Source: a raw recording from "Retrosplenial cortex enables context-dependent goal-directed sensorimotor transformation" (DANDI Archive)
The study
Thirsty head-fixed mice learn to lick for water within 1 s of a 3 ms whisker deflection, but only during one of two background noises (alternating every 20 trials); licking after a 10 ms tone is always rewarded. The authors ask how context changes cortical activity flow from sensation to movement.

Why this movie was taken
One of many sessions, not chosen for what it shows. Awake mouse RD051, left dorsal cortex through the skull, widefield; single cells not resolved. GCaMP6f in layer 2/3 excitatory neurons (line inferred): brighter means more population calcium. One panel: dF/F minus each pixel's 25th percentile, -1.9% (black) to +4.1% (white). 200 frames, 0-29.85 s, 0.15 s each (15 raw frames averaged), smoothed, enlarged 2x; no haemodynamic, motion or bleaching correction, so blood volume can alter brightness. Pink noise (whisker unrewarded). Events: 2.9 s whisker deflection, no lick response; 11.7 s no-stimulus trial, no lick response; 20.8 s no-stimulus trial, first lick ~21.5 s, no water. Other movements unlisted. Orientation is unsure: the caption puts anterior right, midline at the bottom and a flickering non-brain corner top right, but the frames show a bright corner top left, so the picture may be mirrored; area positions are uncertain.

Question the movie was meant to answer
Does cortical brightness change around the whisker deflection, no-stimulus trials or lick, when and where?

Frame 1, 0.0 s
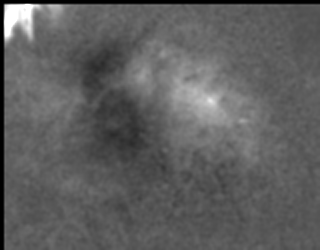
The dorsal cortex of this awake mouse is a sheet of linked areas, imaged here through layer 2/3 excitatory neurons whose GCaMP6f brightens when spiking lets calcium in. Each point pools many cells and their neuropil. From other work, a whisker deflection evokes focal activity in whisker barrel cortex (wS1) and wS2 [PMC8285666] and then whisker motor cortex; if the mouse decides to lick, frontal and tongue-jaw motor areas join in. The study asks where context gates that flow. Pink noise makes whisker licks unrewarded here, so the deflection at 2.9 s tests a sensory response that should not become a lick; the later no-stimulus trials test spontaneous activity and licking.

Before any listed event, the cortex is already unevenly active. One broad anterolateral, oblique territory sits above its own low baseline, with a small brighter focus, while an adjoining territory sits below it and most remaining cortex lies near it. This probably reflects ongoing, internally driven or movement-related activity, perhaps whisking, though no behaviour is shown. The narrow curved line crossing the dim territory looks like a vessel, so blood volume may shape part of this contrast. Other sessions from the dataset share this layout of co-active areas better as drawn than mirrored, so anterior probably lies as the caption says. The oblique territory then covers roughly tongue-jaw S1 and M1, and the dim one roughly whisker S1 and S2. The bright non-brain corner is posterolateral.

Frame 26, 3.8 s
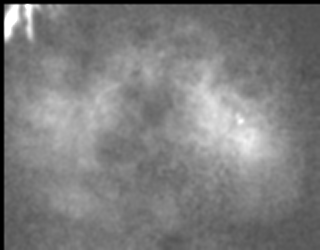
The cortex keeps passing activity among large groups of areas, its blood supply answers one of them, and the whisker deflection at 2.9 s does not stand out from this traffic. Population calcium shifts along the oblique territory, then a brief change at the non-brain corner and opposite edge at about 1.1 s suggests a movement. By 1.2 s an oblique band with two central foci is active, and one compact focus persists to 1.7 s. From 2.0 to 2.4 s a branching tree of vessels darkens over and around that central territory, and the whisker region falls about 1% below baseline. This fits functional hyperaemia, added blood absorbing light within a second of local firing. At 2.5 s a compact, rounded lateral patch becomes active and by 2.7 s it spreads toward the tongue-jaw region. It precedes the deflection, so it cannot be evoked.

In the first frames after the deflection that patch has faded, the oblique territory rises to about 2%, and the whisker region climbs about 1% out of its trough; a small focus follows at 3.3 s between the whisker and tongue-jaw regions. A whisker response could be hidden here, but rises this large occur in the whisker region about one moment in ten, and blood clearance probably contributes. By 3.8 s activity is broad, strongest in the oblique territory, with a second active zone around the whisker region. A weaker version of this layout existed at 0.6 s, so it is probably a recurring network state, perhaps movement- or arousal-related.

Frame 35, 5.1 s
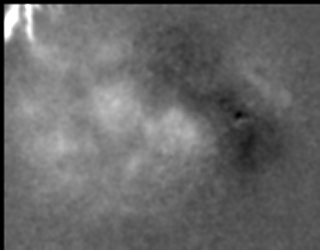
The cortex switches between activity patterns within a few hundred milliseconds, with no listed event to drive it. The oblique territory is still strongly active at 4.0 s, at about 3%, then loses more than half of that by 4.2 s. That speed suggests that its neurons fell quiet together and is fast for a purely blood-driven change, though calcium clearance from GCaMP6f would have to be quick. The territory partly re-engages at 4.5 s along with a neighbouring zone, where active cortex surrounds small dim spots; these may be quiet patches or vessels.

From 4.7 to 5.1 s the territory drops below baseline while two adjoining patches become active, one of them over the approximate whisker region, so the balance between neighbouring areas has reversed. Reduced firing probably contributes. However, a dark vessel-like streak and a sharp dark-bright pair appear as it dims, about a second after its peak, so blood arriving after activity, or slight brain movement, may deepen the dip. At 1–2 s after the deflection, these shifts are too late for a direct whisker response and more likely reflect internal state or unlisted movement.

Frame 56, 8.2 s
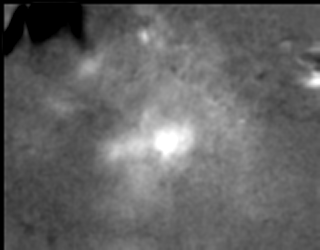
The cortex moves from a slow alternation between neighbouring territories into a sharply focal burst, probably tied to an unlisted movement. The oblique territory stays below baseline through about 6 s and recovers by 6.6 s. A dip of over a second strengthens the case for a blood contribution, though sustained quiet firing could also explain it. Its neighbour activates broadly at 6.6 s, then by 7.2 s the oblique territory joins in while another zone falls below baseline.

At 7.5 s the non-brain corner changes abruptly and stays changed, and a bright feature appears at the opposite edge, suggesting that the animal shifted posture. Only afterwards does the burst build: by 7.8 s population calcium breaks into several foci, and one central focus intensifies until it saturates the display at 8.2 s, with an arm of weaker activity extending from it. Movement before the burst favours sensorimotor firing that accompanies or reports the shift, perhaps in limb cortex, which lies near here on a standard map. Tissue motion could add to small features, but the focus is rounded, has no dark partner and grows in place, so it probably reflects co-active neurons. Nearly 5 s after the deflection, it is not a direct whisker response.

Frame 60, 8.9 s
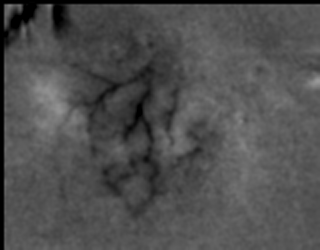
The burst ends and the blood supply appears to answer it. The central focus stays strong at 8.4 s while a second focus at the end of its arm brightens, so two linked sites were co-active; both fade together and are weak by 8.7 s, as expected when firing stops and GCaMP6f calcium is cleared.

As they fade, a branching tree of vessels darkens around and across them, faintly from 8.4–8.6 s and strongly by 8.9 s. These branches partly match those that darkened at 2.0–2.4 s, again after activity in the same central territory, so this looks like one arterial supply responding twice. This is probably functional hyperaemia: active neurons and astrocytes signal arterioles to dilate, and the added haemoglobin absorbs excitation and emitted light. The delay, under a second after the burst built up, fits arteriole dilation known from other work. The branches lack bright partner edges, which argues against sideways motion. Blood therefore also hastens the apparent fade.

Meanwhile a separate patch beyond the tree brightens from 8.7 s, probably renewed neuronal activity elsewhere.

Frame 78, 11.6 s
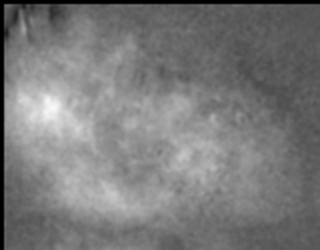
The blood response to the burst runs its course, then the cortex re-activates broadly. The branching vessels darken and widen through 9.3 s, while small foci persist between them and a band of neighbouring cortex brightens, so neurons are still active as blood arrives. By 9.8 s the darkening has spread into the surrounding tissue, and it is deepest at 9.9 s, when much of the central cortex sits at the display floor about 1.6 s after the burst peaked. Most branches then fade by 10.7 s, while diffuse dimming lingers until about 11.1 s. The spread from branches to tissue may show blood volume rising first in visible surface vessels and then in finer ones, but dilation onsets overlap between arterioles and capillaries in whisker cortex [PMC8270975], so the order is not proof of a vascular sequence; quieter firing may add to the dimming.

Population calcium meanwhile grows in the neighbouring territory, and a compact new focus near the midline appears by 10.4 s and widens. By 11.6 s much of the cortex is active, strongest near the patch that brightened at 8.7 s. Blood clearance probably helps this recovery, but the focal rise above baseline suggests firing. It precedes the 11.7 s no-stimulus trial, so that trial did not cause it; arousal or movement is a plausible source.

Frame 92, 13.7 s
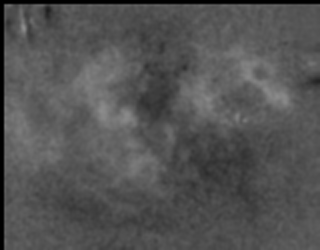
The cortex hands activity from one group of areas to another in steps of a few hundred milliseconds, with no stimulus to drive it. The no-stimulus trial at 11.7 s delivers nothing, so the two foci that sharpen by 11.8 s, an oblique posterior band and a smaller site near the midline, continue the earlier rise. At 12.0 s a narrow central bar reaches the top of the display range and spreads toward the whisker region. By 12.3 s these have faded while a lateral band and the anterior oblique territory light up together, and by 12.6 s the lateral activity condenses into a compact focus. These swings match or exceed anything after the deflection, showing how easily ongoing activity could hide a weak response.

By 12.9 s that focus is dim and surrounded by a curved active band that includes the whisker region. Its neurons probably fell quiet first, with blood possibly deepening the dip by 13.7 s. At 13.2 s the oblique territory forms a new saturating focus. The tissue edge changes at that moment but the non-brain corner does not, so a movement is possible but weakly supported. By 13.7 s this focus has collapsed and part of the adjoining territory is below baseline, probably from reduced firing plus blood, with tissue motion possible.

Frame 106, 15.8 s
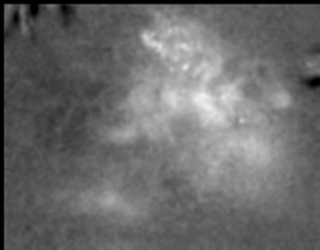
The cortex passes through two brief quiet states and then switches on broadly, probably with an unlisted movement. By 13.8–14.0 s a rounded lateral territory falls to about 1.5% below baseline while small foci at its margins stay active, and one, close to the whisker region, brightens at 14.1–14.3 s with no deflection to evoke it. The territory swings from dim at 14.3 s to about 1.5% above baseline at 14.6 s. This rebound is much quicker than the vessel dimming after the 8.2 s burst and shows no clear tree, so a shared pause in firing followed by renewed firing probably explains much of it, with blood contributing. The adjoining oblique territory stays dim longer, so blood may matter more there.

Activity fades again, and at 15.3 s a wide arc of cortex, including the whisker and lateral regions, dips about 1% below baseline around one modest central focus. By 15.5 s foci reappear in the oblique territory, by 15.6 s they are strong, and by 15.8 s it and its neighbours are co-active, along with a separate patch near the midline. The corner and edge then shift, and fine bright grains in one part confirm some tissue motion, but the broad, smooth rise began a frame or two earlier and fits movement-related firing. No listed event explains it.

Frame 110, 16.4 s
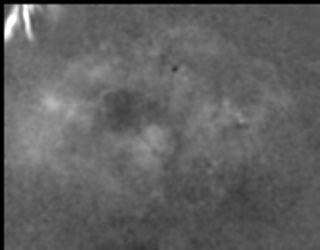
The broad activation collapses within about 0.6 s as population calcium moves to the opposite side of the cortex, again with no listed event. The distant patch is almost gone by 15.9 s, fast even for GCaMP6f decay, so motion or an overall light change may add to its loss. By 16.1 s the co-active territory has contracted to a compact central cluster crossed by thin dark lines, probably vessels, which then fades. Beside it a rounded area falls below baseline, deepest at 16.2 s, probably through reduced firing. Meanwhile the previously quiet cortex near the non-brain corner rises broadly, and a focus there strengthens through 16.4 s, fitting newly recruited neurons.

The fine grains vanish by 16.1 s, just before the corner reverses, so they were probably motion. A branching line beside the new focus is brighter than its surroundings, unlike the darkened tree at 8.9 s: less blood or a small tissue shift could explain it. No comparable vessel darkening has followed this activation yet.

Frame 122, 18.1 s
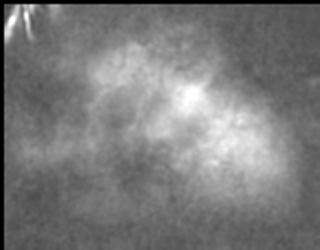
The cortex passes from a fading active state through a brief lull into another large burst, again with no listed event. Population calcium in the cortex near the non-brain corner first strengthens around two foci by 16.6 s. By 17.0 s it has shrunk to one compact focus, with a separate elongated patch and a weak band, and by 17.6 s only diffuse signal remains. A central territory sits below baseline then, probably quiet, though blood could add to the dip.

By 17.9 s a focus and a broad adjoining territory beside that dim cortex are strongly co-active. A rise within about 0.3 s fits synchronous firing better than blood clearance. By 18.1 s activity extends into neighbouring areas around a dimmer rounded patch, suggesting recruitment through cortical connections or shared thalamic or arousal input. The corner changes little at onset, unlike at 8.2 and 15.8 s, so gross motion is a weaker explanation; a small unlisted movement, such as whisking, remains possible.

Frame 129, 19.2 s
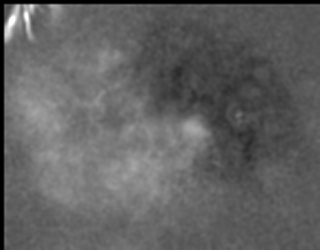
The cortex builds its 17.9 s activation into a strong, sustained burst, then shuts it down abruptly. By 18.3 s population calcium fills the dimmer gap between the focus and its adjoining territory. By 18.5 s an elongated core links them, still saturating the display at 18.6 s, so its true peak is hidden. This fits neighbouring populations recruiting one another or sharing thalamic or arousal input. The steady corner argues against gross motion.

The core contracts by 18.9 s and re-intensifies compactly at 19.1 s, probably a second, more local volley of firing. By 19.2 s only a weak remnant persists, while the surrounding territory is below baseline with elongated, vessel-like dark patches. Calcium clearance alone cannot explain a fall below baseline; silenced firing plus blood recruited by the burst, previously masked by calcium, probably can. The drop within one frame remains surprisingly fast. Modest activity across the opposite cortex argues against overall light loss. All this precedes the 20.8 s trial.

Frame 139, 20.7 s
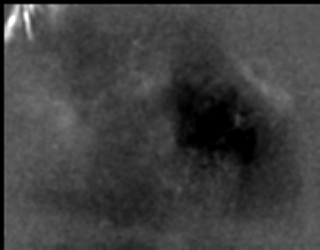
The territory that burst at 17.9–19.1 s falls into a deep, lasting trough, while the rest of the cortex quiets more gradually. At 19.4 s its population calcium briefly rebounds above baseline, with one focus still bright, and by 19.5 s it is fading again between dark, vessel-like streaks. By 19.6 s the whole oblique territory plunges by about 2% in 0.15 s, and from 19.8 s much of it sits at the display floor, hiding its true depth. The steady corner argues against gross motion, and at rest a GFP mouse from this dataset, which carries no calcium signal, never darkened by more than about 1% in that time, so its neurons probably fell silent together, perhaps through inhibition or lost excitatory drive. Depth and duration are another matter: the GFP mouse also fell to its display floor over much of this region for about 1.5 s, beginning during movement. Blood recruited by the burst could therefore account for much of the lasting trough.

The opposite cortex stays active, with a focus strengthening by 20.0 s, then weakens by 20.3 s. By 20.7 s the trough is shrinking from its margins, a thin active or vascular strip borders it, and other areas dip below baseline. Recovery is thus under way before the 20.8 s trial, and could mimic a pre-lick rise.

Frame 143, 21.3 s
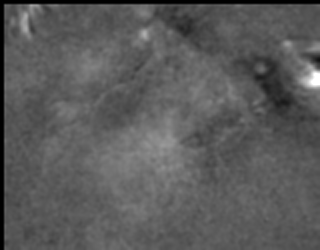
The cortex leaves its trough and becomes broadly but modestly active as the mouse probably begins to move, shortly before its first lick at about 21.5 s. The no-stimulus trial at 20.8 s delivers nothing, so this is self-generated. The trough keeps shrinking through 21.0 s, while population calcium rises in the cortex beside it. By 21.1 s a patch along its margin and a separate small focus are active, and by 21.3 s a broad central territory is above baseline with only a faint remnant of the trough.

Loss of most of that dip within about 0.3 s is fast for blood clearance, so resumed firing probably contributes, perhaps masking remaining blood. Movement at the same moment could also add to the apparent recovery.

The non-brain corner shifts from 21.1 s, and by 21.3 s strong bright-dark features appear at the anterolateral edge. Other mice of this dataset show dark features along the same margin when they lick, so this is probably orofacial movement preceding or starting the detected lick. The smooth central rise could reflect lick preparation or general movement, but motion and recovery prevent a clean separation.

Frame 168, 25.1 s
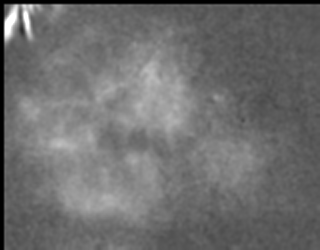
As the mouse licks without receiving water, its cortex engages a central population, then moves through a partial lull into widespread activity. A rounded central focus stands out by about 21.5 s, around the first lick, and lies close to the site of the 8.2 s burst. The anterolateral margin stays strongly dark until 21.9 s, as it does in other licking mice, so licking or facial movement probably continues that long. As the margin recovers, the focus peaks at 22.1 s at about 2.5% and is lost by 22.5 s. This fits lick-related sensorimotor firing, but it is weaker than the bursts at 8.2 and 18.5 s, and its first half overlaps the motion.

By 22.4–22.5 s population calcium is strongest in a more posterior patch beside that focus. Much of the cortex then dims by 23.1 s, and the patch's neighbourhood is deepest at 23.9 s. That delay suits blood arriving after activity; reduced firing probably contributes, since the dip is gone by 24.4 s.

Other areas re-engage from 23.9 s, and by 25.1 s several territories are co-active around a small dim site near the earlier focus. With the corner back close to its pre-lick appearance and steady, renewed firing explains this better than ongoing gross motion, perhaps from arousal or further unlisted movement.

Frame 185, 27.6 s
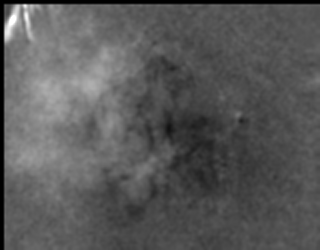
The cortex fires another strong burst about 4.4 s after the first lick, passes activity to neighbouring populations, then falls quiet where it burst. The widespread activity first surges at 25.2 s, thins abruptly in the next frame, and leaves a diffuse central band by 25.5 s. At 25.7 s the oblique territory ignites, rising by up to about 3% within 0.15 s, and by 25.9 s a focus saturates the display and an adjoining territory is co-active. The steady corner favours synchronous firing over gross motion, and no listed event explains it.

By 26.4 s the burst has faded, and by 26.7 s a relatively dark patch overlaps part of the burst's site while a rounded central neighbour becomes active, again where activity peaked at 8.2 s. It is strongest at 26.9–27.0 s, and by 27.2 s it is a compact cluster divided by thin dark lines, probably vessels. The corner dims at 26.6–27.0 s and the opposite edge brightens, suggesting an unlisted movement with this second phase.

By 27.6 s that cluster has collapsed, and dark streaks and diffuse dimming cover much of the burst territory. This again fits silenced firing plus delayed blood inflow, though motion may sharpen the streaks. Cortex near the corner is now broadly active, so the dimming is not global light loss.

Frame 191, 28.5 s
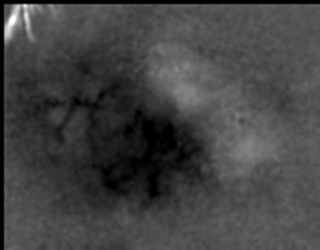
The cortex mounts a third blood response over its central territory, after those at 2.0–2.4 and 8.9 s, then abruptly switches which populations are active. From 27.8 s the streaks widen and join into a branching vessel tree that darkens toward the cortex near the corner, while a diffuse core deepens by 28.1 s. The branches follow much of the 8.9 s tree, stay in place without bright partner edges and the corner is steady, so dilating vessels explain them better than the motion I allowed at 27.6 s. The lag, about 0.6–1 s after the central cluster and 2 s after the 25.9 s burst, fits functional hyperaemia driven mainly by the cluster. All three trees follow activity in this territory.

Neurons between the branches remain active: two small patches, apparently one active zone divided by a vessel, strengthen through 28.4 s. By 28.5 s they collapse as a band beyond the dark core lights up and joins a focus growing there since 28.2 s. Such an opposed exchange within one frame is hard for blood alone; probably firing stopped on one side, exposing accumulated blood, and rose on the other. Quiet neurons may also deepen the core.

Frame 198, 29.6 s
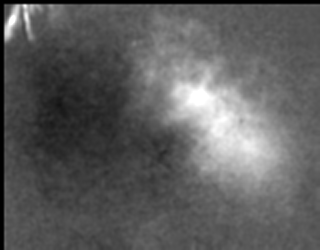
The cortex clears most of its blood-darkened trough and, after two short-lived activations, fires another strong burst. By 28.8 s the active band beside the dark core has condensed into a rounded lateral focus of nearly 3%, while the core lightens and the vessel branches thin. The focus has mostly gone by 29.0 s, as expected when a brief volley ends, though GFCaMP6f clearance alone would hardly be so quick. The core darkens again with it at 29.0 s before lightening by 29.1 s. Such back-and-forth within 0.3 s is fast for blood filling and emptying, so changes in firing probably ride on a slower blood signal.

Diffuse dimming without clear branches persists near the corner, fitting lingering capillary blood, quiet neurons or both. The territory beyond the core stays modestly active. At 29.4 s a new focus ignites at its margin, and by 29.6 s both form an oblique band that saturates the display. The steady corner favours recruited firing over motion. About 8 s after the first lick, no listed event explains this burst, which again exceeds anything after the whisker deflection.

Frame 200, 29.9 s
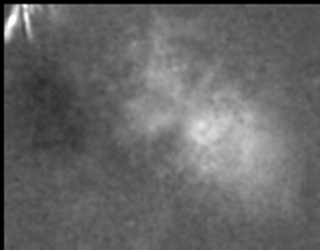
The burst ends as its activity spreads into neighbouring cortex. The saturated focus fades first, from about 3.4% to 2.7% within 0.15 s and then to less than half, while the rest of the oblique band declines more slowly, fitting a brief volley followed by calcium clearance. Population calcium meanwhile rises on the band's inner side, where a broad patch fills in by 29.7 s. By 29.9 s one compact focus remains along the inner part of the band; its neurons were already strongly active at 29.6 s and simply hold their activity while the rest falls. Local or shared inputs probably sustain these neurons and recruit their neighbours.

The dim cortex near the corner recovers about halfway over the same 0.3 s with the corner steady. That is fast for blood clearance, so quiet neurons, now firing again, probably explain part of its dimming alongside lingering blood. No vessel tree follows this burst before the recording ends; the time left is too short to expect one.

Overall, the deflection and the no-stimulus trials evoke no distinguishable response; lick-period activity is modest and inseparable from movement or ongoing fluctuations.

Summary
The dorsal cortex works as connected areas whose layer 2/3 excitatory neurons fire in shifting coalitions. GCaMP6f reports their pooled calcium, while blood absorbs light and can darken the same tissue. A GFP mouse from this dataset, with no calcium signal, shows that blood and movement alone can produce changes of several percent.

Activity was already uneven at 0.0 s, and neighbouring territories then alternated within a few hundred milliseconds. Strong bursts formed at 8.2, 12.0, 13.2, 17.9–19.1, 25.9 and 29.6 s, with a broad activation at 15.8 s. None is explained by a listed event; unlisted movement, arousal or internal dynamics are plausible sources. A corner change preceded the 8.2 s burst by about 0.7 s, suggesting movement, but the 18.5 s burst grew with the corner steady.

Many bursts gave way to dips below baseline. Branching vessels darkened over one central territory three times, at 2.0–2.4, 8.3–10.5 and 27.3–28.8 s, as expected if active cortex recruits blood. The plunge at 19.6 s began faster than blood changed in the resting GFP mouse, so neurons probably fell silent together, but blood may explain its depth and duration. Around the first lick, the cortex rose modestly while recovering from that trough. The last burst was fading into neighbouring cortex at 29.9 s.

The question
Partly. Brightness clearly changes, but no change can be assigned to an event. After the 2.9 s deflection the approximate whisker region rose about 1%, climbing out of a trough with vessel darkening, and the anterolateral oblique territory reached about 2%. Rises this large in the whisker region occur about one moment in ten; by the same measure, most rewarded deflections in two other mice, which led to licks, stood out. The broad activity at 3.8 s came late and resembled the 0.6 s layout. The foci at 11.8 s continued a rise already present at 11.6 s, and the central bar at 12.0 s is typical of ongoing swings. A central focus appeared around the lick, from about 21.3 s, and peaked at 22.1 s at about 2.5%, but trough recovery and movement signs at the corner and anterolateral margin from 21.1 to 21.9 s confound it. One trial per event cannot exclude a weak response. The caption's orientation fits other sessions, so areas can be named only approximately, and one noise context cannot test gating.

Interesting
1. One central territory recruits visible vessels. All three vessel trees followed activity in the same central territory (1.2–1.7, 8.2 and 27.0 s) by about a second or less, yet none followed its weaker activation at 16.1 s or its lick-time focus at 22.1 s. Blood supply may depend on burst site, strength or movement. I am fairly confident that the trees are vascular, less so about selectivity. Test with interleaved haemoglobin-sensitive reflectance imaging and body video.

2. Abrupt silences or blood? A lateral territory fell to about −1.5% by 14.0 s and rebounded within 0.6 s; the oblique territory stayed at the display floor for over a second from 19.8 s. This could mean shared inhibition or withdrawn thalamic drive, but the GFP mouse also reached its floor over much of the same region for about 1.5 s, beginning during movement. Low to moderate confidence. Test with haemodynamic correction, electrode recordings and interneuron imaging.

3. Recurring coalitions. The oblique territory, probably tongue-jaw sensorimotor cortex, repeatedly exchanged activity with its neighbours (5.1, 17.9, 29.6–29.9 s). They may be a preferred orofacial network, engaged by whisking or jaw movement. Low to moderate confidence. Test whether whisker, face and body video predicts these patterns across sessions, then map areas by evoked responses.

